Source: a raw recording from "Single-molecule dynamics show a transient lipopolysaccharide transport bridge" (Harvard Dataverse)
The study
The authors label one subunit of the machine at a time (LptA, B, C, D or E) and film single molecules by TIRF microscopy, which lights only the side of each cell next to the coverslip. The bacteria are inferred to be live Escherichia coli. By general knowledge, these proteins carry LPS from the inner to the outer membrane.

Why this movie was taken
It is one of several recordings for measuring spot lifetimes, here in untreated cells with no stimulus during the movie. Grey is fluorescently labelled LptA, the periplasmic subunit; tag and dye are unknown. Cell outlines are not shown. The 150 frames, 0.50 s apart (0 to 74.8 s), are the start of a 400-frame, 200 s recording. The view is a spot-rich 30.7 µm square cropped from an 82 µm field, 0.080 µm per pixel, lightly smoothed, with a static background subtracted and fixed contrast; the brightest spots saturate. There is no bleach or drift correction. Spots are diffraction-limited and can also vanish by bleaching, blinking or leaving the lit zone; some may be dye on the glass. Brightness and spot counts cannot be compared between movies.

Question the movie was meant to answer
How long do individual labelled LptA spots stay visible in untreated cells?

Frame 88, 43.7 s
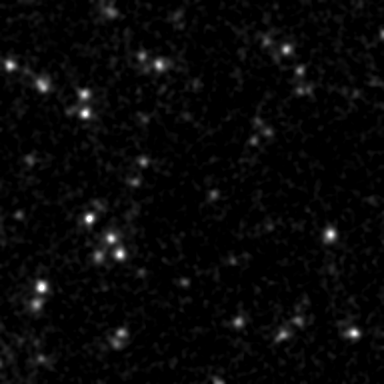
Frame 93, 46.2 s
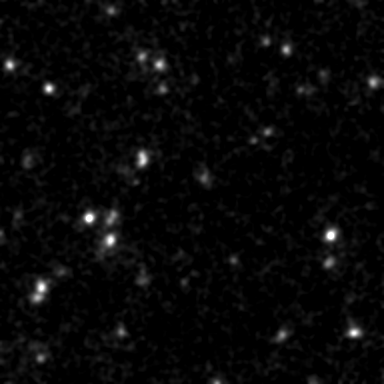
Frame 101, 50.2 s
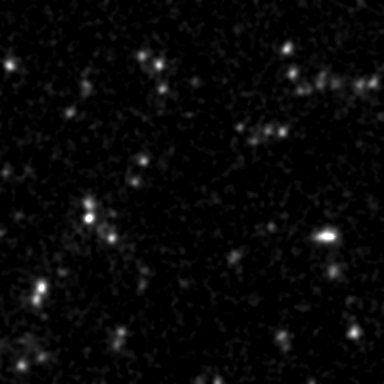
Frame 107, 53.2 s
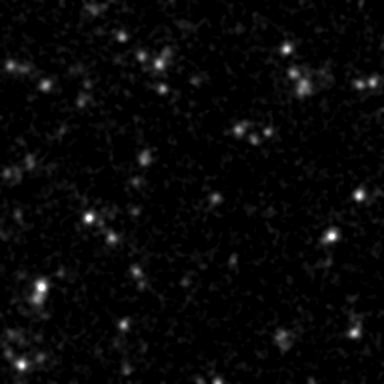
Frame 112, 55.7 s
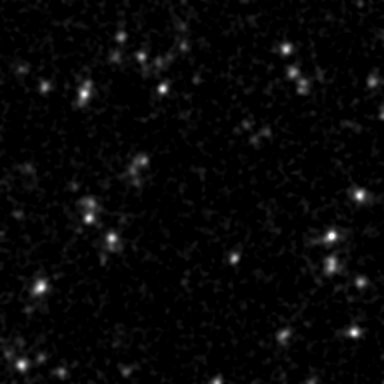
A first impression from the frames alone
The same two LptA addresses are emptied and refilled over about 30 s. Seen: spots occupy two positions about 1.5 µm apart at 42.7 to 43.7 s. Both are empty at 46.2 s. A bright spot is back within about 0.3 µm of the upper position at 55.2 to 59.7 s, and the lower position refills at 59.7 to 61.2 s. The lower one is seen again at 63.8 to 70.3 s. The notes treated these as separate captures and never matched their positions. Inference: docking sites may outlast each bound LptA, as if an LptC or LptD half-bridge stays put and unlabelled while LptA exchanges. Established: LptC and LptD are membrane-embedded partners of LptA, so a fixed empty dock is plausible. Alternatives are long blinking of the same dyes and chance coincidence. The change of brightness and shape between visits argues somewhat against simple blinking.

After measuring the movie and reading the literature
Two LptA spots vanish and return in place
In one bacterium, two glowing dots of a lipid-transport protein went dark and about ten to fifteen seconds later dots reappeared within roughly 40 nanometres of the same two places, but the movie cannot say whether new molecules docked there or dyes already there lit up again.

The tests that would decide the mechanism could not be run: dark-gap lengths in fixed cells, and two-colour LptA with LptC or LptD, are not among the listed movies. So the return is shown; its cause is not.

LptA is the soluble periplasmic part of the LPS bridge and is recruited by membrane docking sites (PMC8727689). Does a dock outlive the LptA it holds? In 1 cell, two positions 1.55 µm apart are lit, go dark and are lit again. The two visits differ by about 30 nm (upper) and 37 nm (lower); continuously lit spots repeat to 13 nm median, 30 nm at the 90th percentile. The upper case is weak: its first visit has one bright frame, passing signal fills its gap, and the automatic test does not count it. Joint returns of neighbours were found automatically in 0 of 6 movies, so the pair is a single post hoc case.

For a new molecule at the lower address: it returns 2.5 times dimmer, a change seen in 0 of 51 lit tracks, and a dim mobile spot lies nearby just before, although that path is broken for two frames. For dyes waking in place: a neighbouring spot nearly vanishes for about 9 s and returns at similar amplitude, and the upper spot's second visit switches abruptly.

Over four LptA movies, 14 of 268 vacated sites refill within 120 nm. A null using only earlier detections in the cell area expects 4.8 (none of 50,000 draws as high); within 60 nm it is 7 against 1.6 (p = 0.0004). Two nulls went the other way: earlier mobile positions gave 1 of 90 against 1.3 expected (underpowered), and a control biased towards occupied places gave 24.5 expected. Above-chance return fits blinking as well as docking. LptB plus LptC return in 4 of 84 (Fisher p = 1.0), so nothing is specific to LptA, though the samples are small. Of 13 clean LptA returns, 8 change amplitude beyond ordinary within-track change and 5 do not, suggesting mixed causes.

Processing: smoothing is described as light Gaussian smoothing and should not create returns. The 2x enlargement does not lock positions to pixels. Background and contrast are fixed; the first-150-of-400 excerpt and crop truncate later returns rather than create them; the brightest spots saturate, but these peaks are below 255.

I put the standing-dock reading at about 28%. The source paper could not be opened. Repeated lighting of single dyes over seconds is documented (PMC7536177). What would be new is reuse of one LptA address, resting here on one firm address in one cell.

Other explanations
1. Persistent unlabelled LptC or LptD dock with LptA exchange: about 30%. For: LptA returns exceed a causal in-cell null (7/267 within 60 nm, 1.6 expected, p = 0.0004; 14/267 within 120 nm, 4.8 expected, none of 50,000 draws); 8 of 13 clean LptA returns change amplitude by more than |log2| 0.27 (ratios from a check, threshold). Against: the null built on earlier mobile-spot positions shows no excess (1/90, 1.3 expected; underpowered); LptB and LptC return too; about 95% of vacated sites do not refill in the window; 5 of 13 returns keep their amplitude, as blinking predicts.
2. Pure dark states of the same dyes for this pair: about 20%. For: the neighbouring spot's 9 s near-dark gap. Against: L's amplitude change, which needs two dyes or a changed dye state. The excess over random places does not separate this from rival 1, since both return to the same place.
3. Chance landing: about 5% (6e-5 geometric before selection). The population counts allow that several of the 14 LptA returns are chance (4.8 expected).
4. Generic hot spot (contact line, lit depth, wall geometry): not separately weighted; no cell outlines.
Drift, repeated frames (minimum frame difference 4.25) and pixel locking do not produce it.

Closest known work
PMC8727689 (opened by keyword), nearest on the biology: LptA is recruited by docking sites in the inner and outer membranes and degraded without them. Same: membrane docks for LptA. Differs: biochemistry, no single-molecule positions or reuse. Left as new: possible reuse of one address in a live cell, unproved here.
PMC7536177 (opened by keyword), nearest on the rival: single fixed emitters, including PA-JF549, light up repeatedly on second scales with a long off-time tail. Differs: other probes and conditions; the dye here is unknown.
PMC13742822 (opened, 1,786 characters only): cryo-EM of LptH docking on LptC in Pseudomonas; nothing on reuse.
PMC12738788 (opened by keyword, no match).
PMC4161238 (not opened, search abstract): FliN exchange in the flagellar motor, subunits exchanging in a standing machine.
PMC10842706 (source paper): could not be opened; title only.

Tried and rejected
Raw counts of successive static tracks gave a huge excess within 80 nm in every movie (41 pairs in the main movie); requiring the site to be truly dark left 4 returns there, 3 clean, so most raw pairs are probably broken tracks. A displaced control requiring a detection at any time gave no LptA excess (14/268 observed, 24.5 expected) but selects occupied places, including later landings, and was discarded as biased. The unrestricted displaced control can fall outside cells. The whole-movie cell mask (9/233, 2.9 expected, p = 0.0009 at 120 nm; 5/235, 2.2 expected, p = 0.058 at 90 nm; 4/234, 0.9 expected, p = 0.011 at 60 nm) was replaced by a mask using only detections up to each vacating, which still includes some off-cell area near the edge. The LptB p-value has a zero-expectation null and is not meaningful; LptC was not significant. Brightness change between visits varied by movie (median |log2| 0.08–1.2, 1–4 returns each) against 0.41–0.59 for unrelated neighbours. Gap lengths were too sparse to fit. Spike-in: the tracker found both visits of 20 of 20 synthetic bright two-visit spots in empty background; recovery in crowded cells was not tested. A check was a syntax error.

